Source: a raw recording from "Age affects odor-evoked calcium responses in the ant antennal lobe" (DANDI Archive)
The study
The authors image the antennal lobe of living clonal raider ants (Ooceraea biroi) to ask whether odour coding differs between young, nurse-like ants (about two weeks old) and older, forager-like ants (about two months old). Ants received five general odorants and two alarm pheromones, at 3% or 48% in paraffin oil.

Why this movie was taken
It is one recording of many in that comparison, not chosen for what it shows. A 61-day-old worker (ant5, 11 January 2023) receives 3% 4-methyl-3-heptanone, an alarm pheromone, triggered from 2.4 to 7.4 s. GCaMP6s in Orco-positive olfactory sensory neurons reports calcium in their axons in the glomeruli. Right antennal lobe; up is lateral, right anterior, though the picture may be rotated or mirrored. Top row: mean of 4 planes 25-70 µm deep; bottom: 4 planes 85-130 µm deep. Left: fluorescence. Right: dF/F against the first 3 volumes (dark grey no change, brighter a rise, darker a fall). 40 volumes, 1.21 s apart, 0-47.18 s; 0.385 µm pixels. Only 8 of 33 planes are used, so some glomeruli are missed. Planes are aligned in x and y only; depth motion can cause flicker or mottling, and bleaching slow dimming. Rows have separate contrast.

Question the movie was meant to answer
Does calcium in the antennal lobe change around the odour presentation, and if so where, when and in which direction?

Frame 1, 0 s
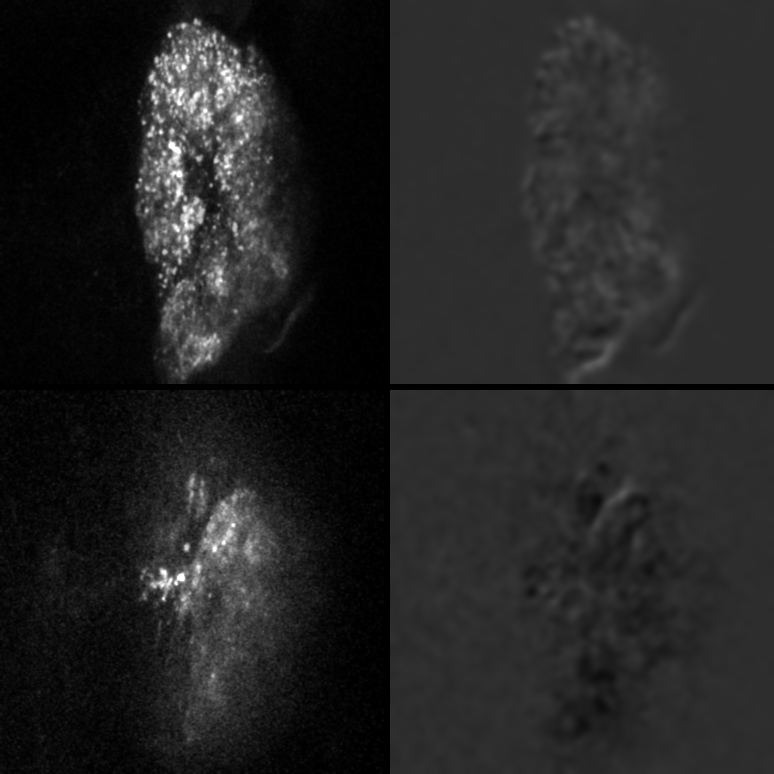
The axon terminals of olfactory sensory neurons fill this ant's antennal lobe, the first relay for smell in the brain. Each neuron's odorant receptor, paired with the co-receptor Orco, opens a cation channel when odour binds on the antenna. Spikes travel down the antennal nerve, and calcium enters the terminals to drive transmitter release onto projection neurons and local interneurons. In insects, axons sharing a receptor generally converge on one glomerulus, so odour identity becomes a spatial pattern; clonal raider ants have about 500 glomeruli. GCaMP6s reports this sensory input, not the projection neurons' output. The experiment asks which glomeruli a low dose of alarm pheromone recruits in an older, forager-like worker.

Before the odour, the lobe is at rest. Its resting fluorescence outlines closely packed glomerular neuropil in the shallow planes, around an unlabelled gap that is probably tracts or neuropil without these axons. Bright puncta may be axonal swellings or aggregated indicator. Deeper, scattering dims the signal, and bright strands are probably axon bundles. No glomerulus stands out as active: dF/F is near zero, as expected for a volume within its own baseline, and the thin paired light and dark edges fit slight tissue movement better than calcium.

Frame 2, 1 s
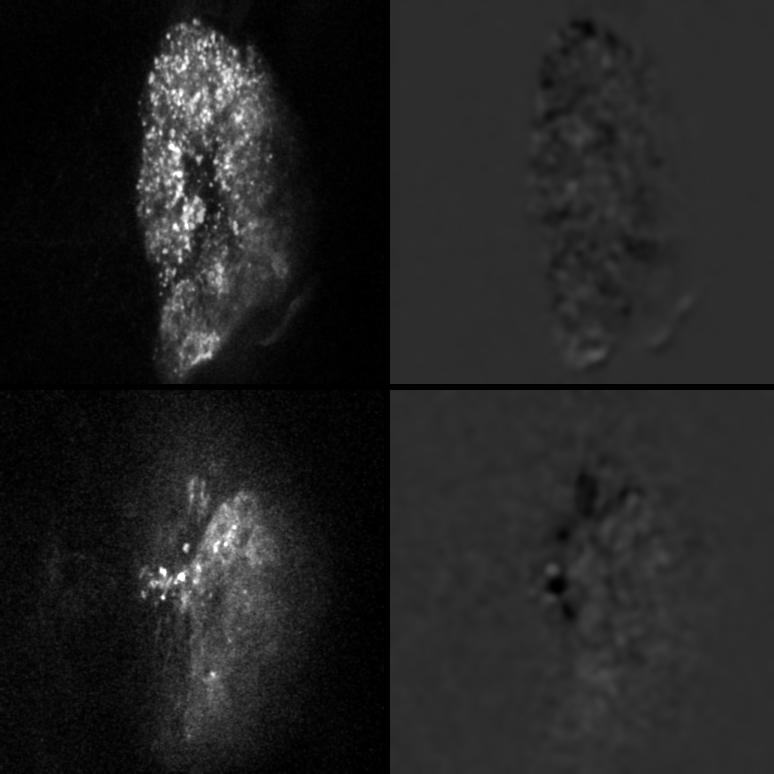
The antennal lobe is still at rest, because the odour is not triggered until about 2.4 s. Olfactory sensory neurons in other insects fire spontaneously without odour, so their terminals probably hold some resting calcium, but here no glomerulus rises as a unit. The shallow glomeruli show only fine mottling and keep their pattern, although the whole shallow lobe dims by about 7% from the first volume. A drop shared by every glomerulus before any odour is more likely early bleaching or settling of the tissue than a fall in calcium.

The strongest local change is in the deep planes, where the bright puncta, probably axonal swellings or bundles cut in cross-section, show sharp dark spots, one with a bright spot beside it. A small bright structure shifting sideways or in depth explains that pairing better than calcium leaving one terminal and entering its neighbour. The deep neuropil is faintly brighter, within the flicker between these volumes.

One elongated axon-like strand beside the deep neuropil is below baseline in both volumes. As this baseline includes the next volume, that may only mean the strand is brighter there, not that its neurons are inhibited.

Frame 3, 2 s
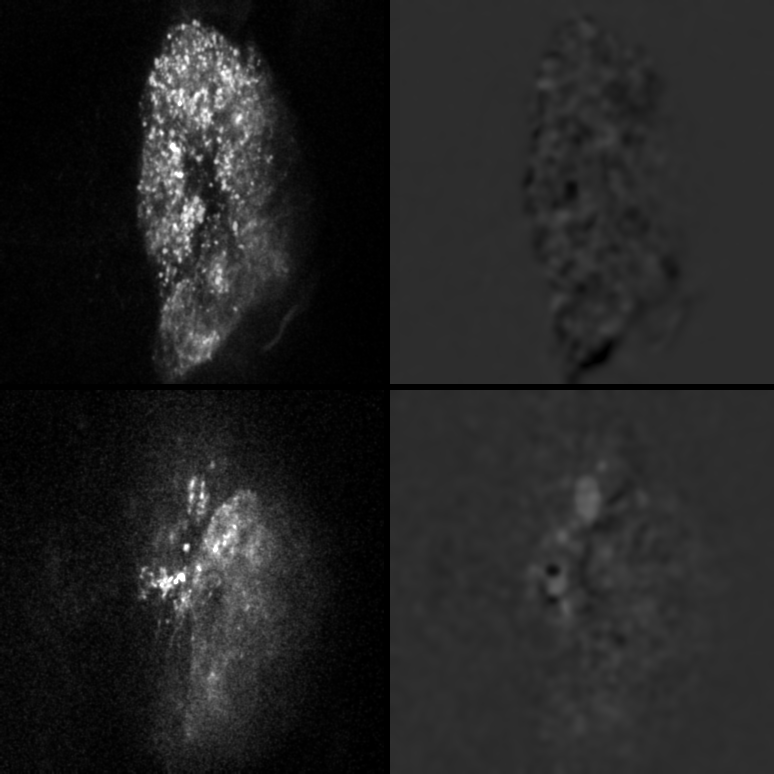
Odour delivery is triggered at about the time of this volume, so this is either the last moment of rest or the very start of stimulation. Vapour must still reach the antenna and spikes must reach the terminals, where GCaMP6s itself rises slowly.

One small compartment beside the deep neuropil goes from about 10% below to 20% above baseline as a whole. It is the axon-like strand I described earlier: it now fills an oval about 17 by 11 µm, but its fluorescence still shows two parallel, beaded strands. It could be a small glomerulus or a pair of axon bundles. Calcium entering terminals that share a receptor could light it this way, and its dF/F is understated because this volume is part of its own baseline.

Tissue movement is still a strong alternative: the strands widen and sharpen as they brighten, the neighbouring puncta swap bright for dark, and the shallow lobe's lower edge, slightly bright before, turns dark. The deep neuropil as a whole continues the faint brightening seen at 1 s, to about 5% above baseline, with no glomerulus standing out, and the shallow lobe shows only mottling. A sustained rise in the oval during the odour would favour calcium.

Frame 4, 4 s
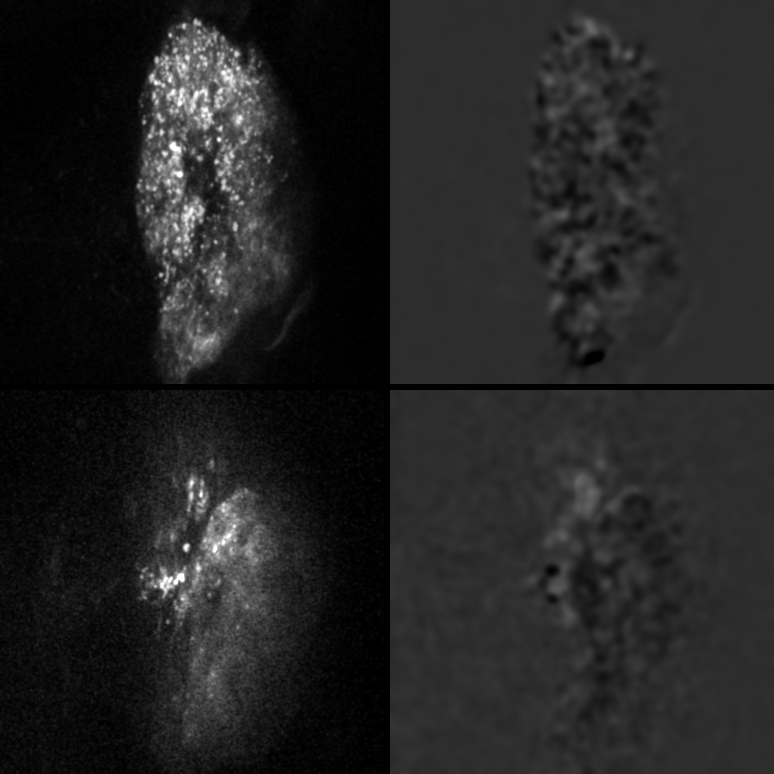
Odour has now been triggered for about 1.2 s, but the olfactory sensory neurons show no clear glomerular recruitment. Calcium entering a responding glomerulus should build as its axons keep firing and GCaMP6s catches up. Instead, the small oval beside the deep neuropil stays above baseline but grows patchier and no brighter, and its flanks change shape in the fluorescence. That weakens the calcium reading I offered at 2 s and favours a shift in depth, though a weak, early response is still possible.

The deep neuropil turns mottled and mostly slightly darker, with a dark rounded patch rimmed by a brighter edge, while the neighbouring puncta keep their paired bright and dark spots. Presynaptic inhibition by local interneurons can reduce terminal calcium in other insects, but edges like these fit movement better. The shallow glomeruli are also more mottled, partly because this is the first volume outside the baseline, so its differences are no longer averaged down.

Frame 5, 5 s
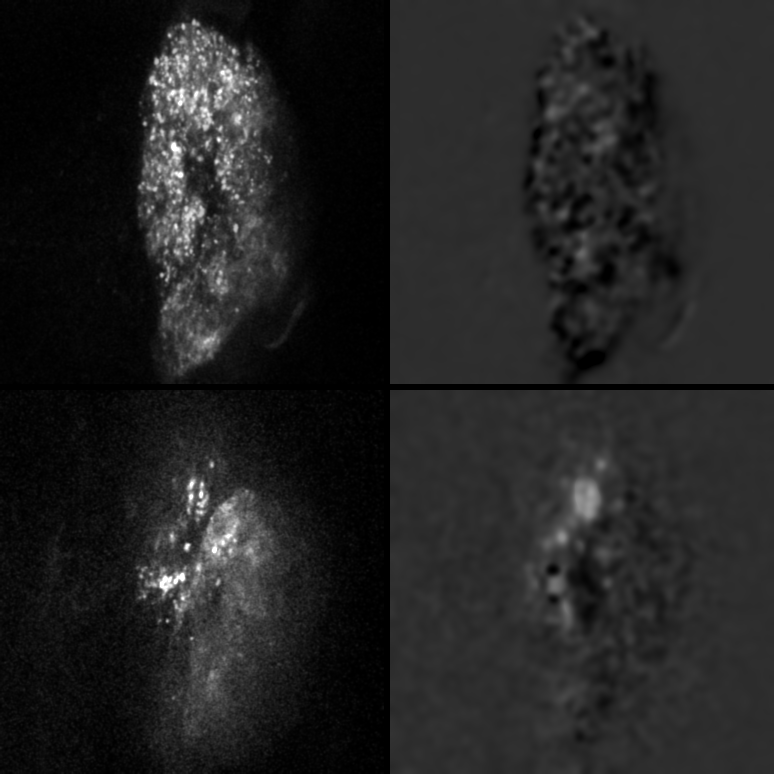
Calcium may be rising in olfactory sensory axons of one small deep compartment, but tissue movement explains the change at least as well. The oval beside the deep neuropil has brightened fairly evenly to about 50% above baseline, some 2.4 s after the trigger. Calcium accumulating as axons with one shared receptor keep firing would fill a compartment this way. Calcium alone, however, should not change its form, and here its two strands also look wider and more sharply beaded in the fluorescence.

Two small spots flanking the oval rise with it, and so, more weakly, do the neighbouring puncta and the tissue below them. The spots may be axons of the same neurons, which this view cannot trace, but a shared shift toward focus would raise all of these together.

Movement is clearly present elsewhere: the shallow lobe drops by about 6%, most along its margins and lower tip. A smooth fall after odour offset would favour calcium in the oval; a rise and fall shared with its neighbours would favour movement. No shallow glomerulus lights up as a unit, so the oval is the only visible candidate for a response to the pheromone.

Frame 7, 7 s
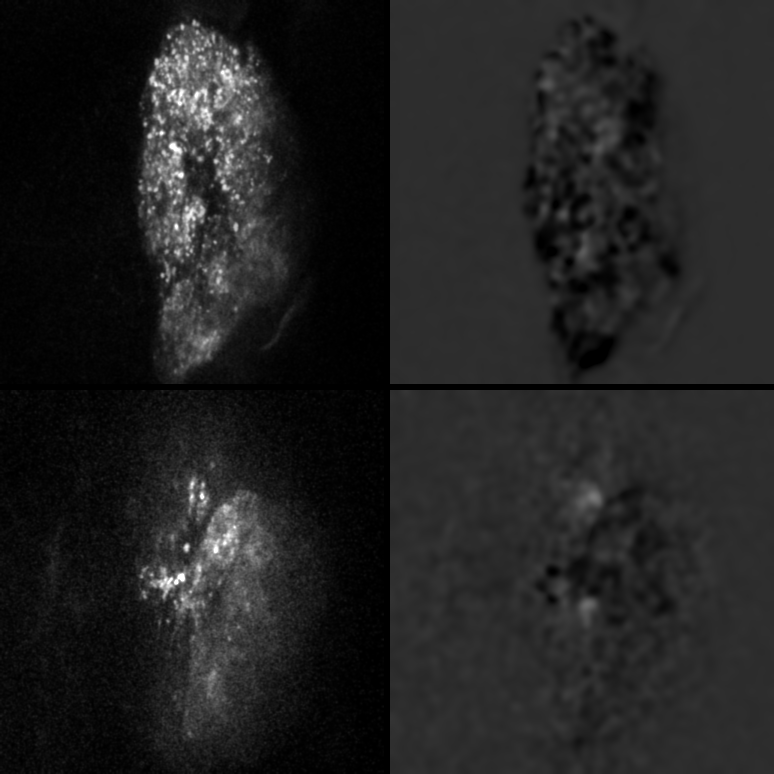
The deep oval's signal is already fading, although the odour trigger runs until about 7.4 s. It falls from about 50% above baseline at 5 s to 34% at 6 s, in a smaller area, and by 7 s to a diffuse glow of about 18%, strongest on the side facing the deep neuropil; the two flanking spots have nearly gone. If this is calcium, its entry into the terminals fell during the stimulus. Receptor adaptation or GABA release from local interneurons onto the terminals could do this; in flies, GABA receptors on sensory terminals sharpen their responses [PMC4994068], but neither process is visible here. GCaMP6s decays slowly, so the drop in entry would have begun earlier.

Movement remains at least as likely. The flanking spots, the neighbouring puncta and the tissue below them all fall over the same volumes, a dark arc now follows the deep neuropil's margin beside the oval, and the shallow lobe's lower tip stays dark. The rise was not sustained, and a fall before odour offset cannot settle its cause. No shallow glomerulus has lit up as a unit.

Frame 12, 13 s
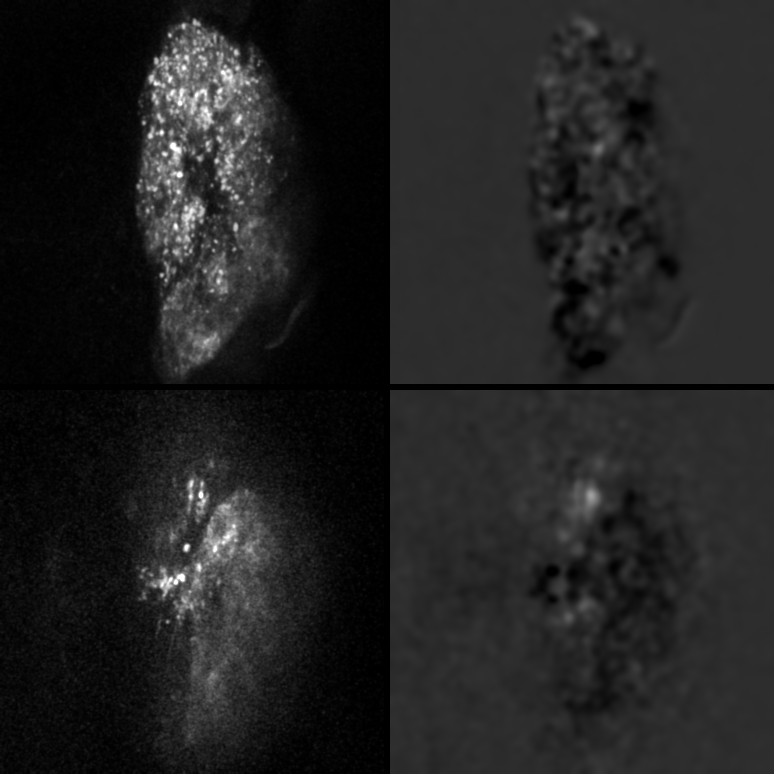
The olfactory sensory axons show no orderly recovery after the odour trigger ends at about 7.4 s. In a glomerulus clearing its calcium, GCaMP6s should dim smoothly over a few seconds. Instead, the oval beside the deep neuropil is weak at 8 s, brighter at 11 s, nearly gone at 12 s and bright again at 13 s. It is consistently brighter on its side facing the neuropil, rather than evenly filled as at 5 s.

Renewed firing could raise calcium again, but the neighbouring puncta and the tissue just below them brighten at 11 s, dim at 12 s and partly recover at 13 s in step with the oval. Tissue rocking in depth explains this linked flicker better, and it weakens the case for calcium in the 5 s rise.

The deep neuropil now sits more broadly below baseline, without a clear link to the oval's flicker. Bleaching or a lasting depth shift could do this; inhibition of the terminals is not shown. One small shallow patch, about 8 µm across at the edge of the unlabelled gap, has stayed roughly 10-20% above baseline since 4 s and does not fall after the odour ends. That weak, lasting rise fits a displaced edge at least as well as calcium. No shallow glomerulus responds as a unit.

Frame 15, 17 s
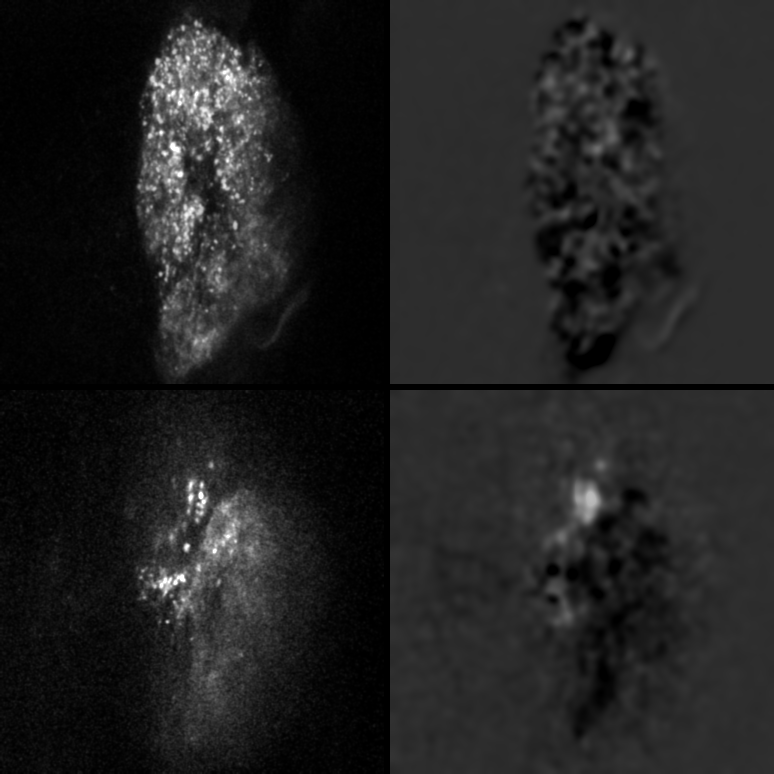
The oval beside the deep neuropil climbs again, about 6-10 s after the odour trigger ended, but this is more likely slow tissue drift than renewed olfactory input. Its side facing the neuropil brightens first, and by 17 s the whole compartment is lit, with its two rows of puncta crisper in the fluorescence, as if moving into focus. Over the same seconds the deep neuropil darkens, most clearly along its lower strip, and the shallow lobe's dark lower tip grows. A curved fibre outside the shallow lobe gains a bright edge at 17 s, which fits a shift of the whole tissue.

Lingering odour or delayed firing could refill these terminals with calcium, and the steady rise is less like the rocking I proposed at 13 s. But because the oval can fill without odour being delivered, its 5 s rise is weaker evidence for a pheromone response. The shallow glomeruli still show mottling, with none rising as a unit.

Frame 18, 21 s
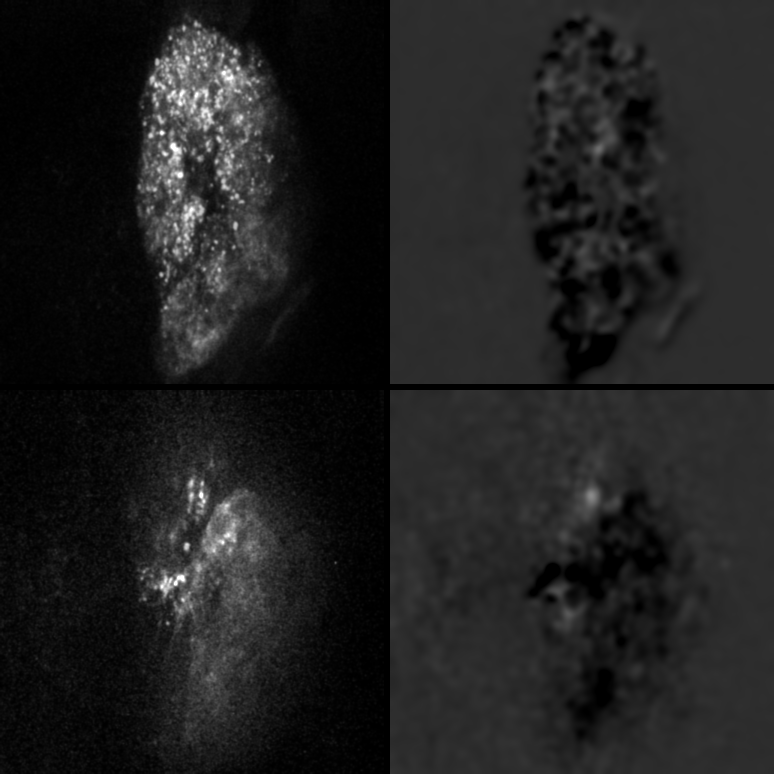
The deep oval compartment goes back to flickering instead of holding or smoothly clearing calcium, 10-14 s after the odour trigger ended. Its lit area shrinks at 18 s, fills again at 19 s and is down to one weak spot at 21 s. Calcium can rise and fall in bursts, but GCaMP6s decays slowly, so losing more than half of the signal in one 1.2 s volume fits movement better. The slow drift I favoured at 17 s cannot be the whole story; faster rocking must add to it.

At 21 s the deep neuropil darkens abruptly and a dark band joins the neighbouring puncta, just as the oval dims. Between 13 and 17 s the neuropil grew darker as the oval brightened, so the two do not keep a fixed relation, and repeated rocking along one path is too simple. Inhibition of the terminals could darken neuropil, but the simultaneous change in the puncta points to a tissue shift. No shallow glomerulus rises as a unit.

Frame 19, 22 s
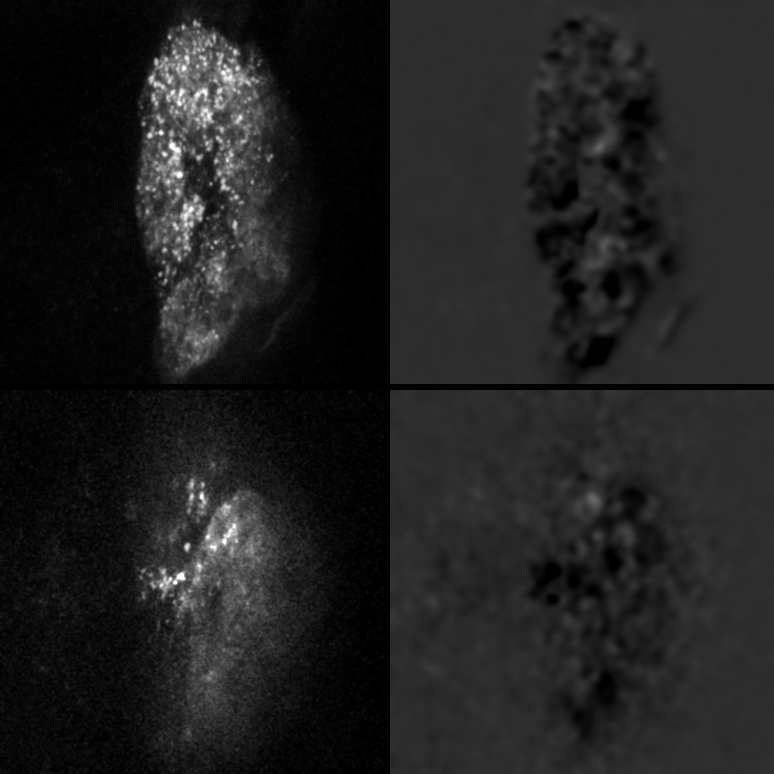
The deep neuropil's abrupt darkening at 21 s reverses within one volume, about 14 s after the odour trigger ended, so it was probably a brief tissue shift, not lasting inhibition of the olfactory axon terminals. The neuropil returns to a mixed mottle, with one rounded patch slightly above baseline. In the same step, the dark band across the neighbouring puncta breaks into separate spots, though the puncta grow no brighter overall, and the bright patch below them fades. Terminals released from inhibition could regain calcium this quickly, but that would not readily explain why nearby structures change in the opposite direction at the same moment.

The oval beside the neuropil keeps only a weak, diffuse spot, so it shows no renewed filling. The shallow glomeruli gain a few dark patches along one flank while the deep neuropil brightens, which is hard to explain by bleaching alone. The rounded deep patch is no larger than recent flicker, so it is not evidence of a late response.

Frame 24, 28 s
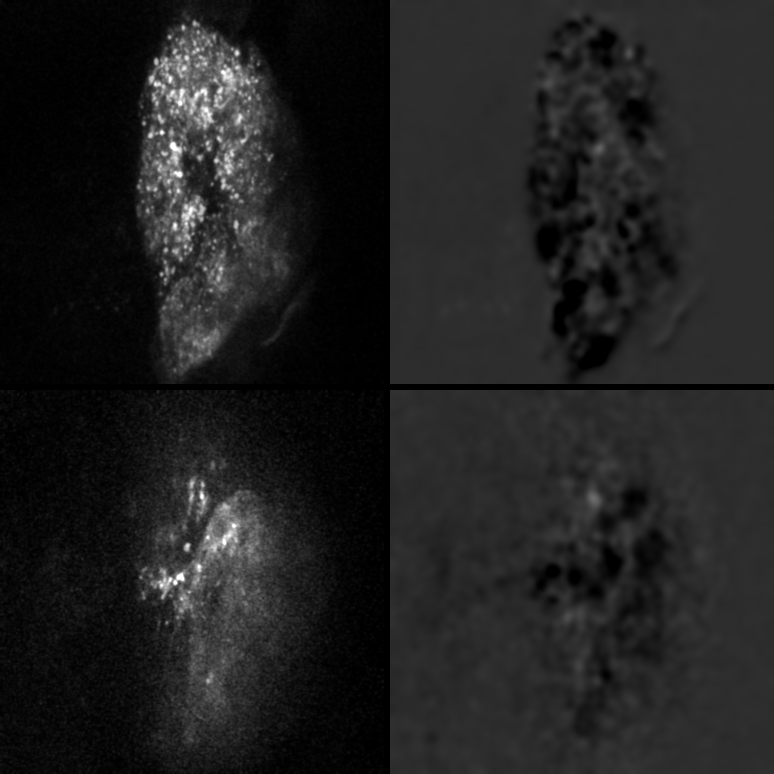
The olfactory sensory axons show no sustained late response 15-21 s after the odour trigger ended. The oval beside the deep neuropil is nearly dark at 23 s, partly fills at 25 s and shrinks to a small spot by 28 s. This single-volume flare, with no odour being delivered, again limits what its 5 s rise can say about the pheromone. Spontaneous firing could contribute, but the puncta separate and the patch below them brightens at 25 s too, favouring movement.

The deep neuropil darkens again at 23 s, so the recovery I described at 22 s did not last. Several rounded patches then stay below baseline through 28 s. They could be glomeruli with less terminal calcium, but bleaching or a lasting depth offset would look similar. The neuropil's lower strip lightens by 28 s, which bleaching alone cannot explain. The shallow glomeruli keep their mottling and dark lower tip, with none rising as a unit.

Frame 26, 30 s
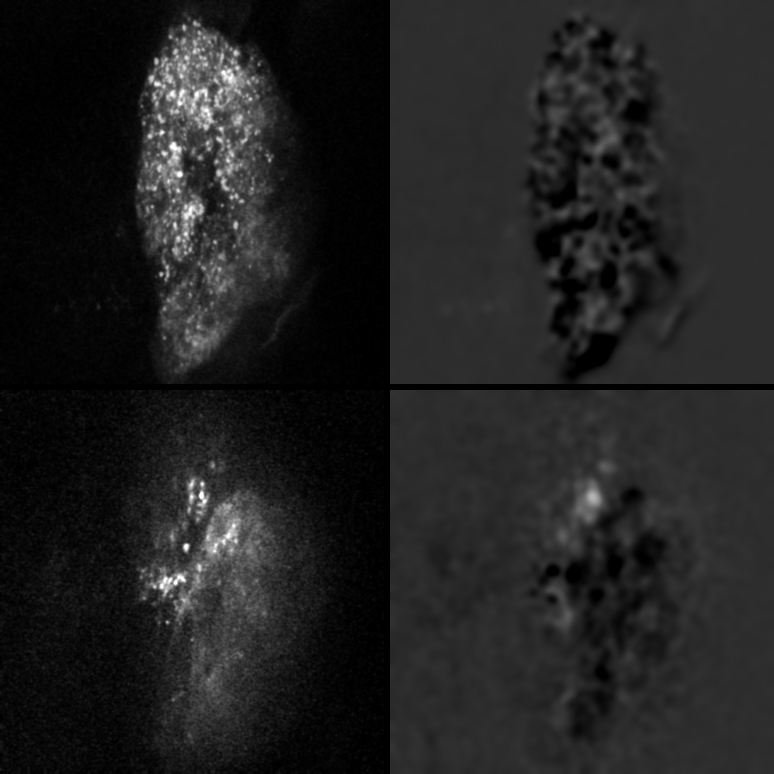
The oval compartment beside the deep neuropil brightens again over two volumes, 22-23 s after the odour trigger ended, so the pheromone is unlikely to be driving it. Its side facing the neuropil lights first, then most of the compartment by 30 s, with two small flanking spots. This resembles the 5 s pattern, so the shared rise of oval and flanks is not specific to the odour.

Spontaneous bursts in axons sharing a receptor could raise terminal calcium like this. A tissue shift fits better: by 30 s the puncta below gain a curved bright patch, the deep neuropil's lower strip darkens again, the shallow glomeruli become more coarsely mottled, and the fibre outside the lobe shows stronger paired bright and dark edges. Structures so far apart, at both depths, are unlikely to change calcium together. The strip's darkening also shows that its lightening at 28 s was not a lasting recovery. No shallow glomerulus rises as a unit.

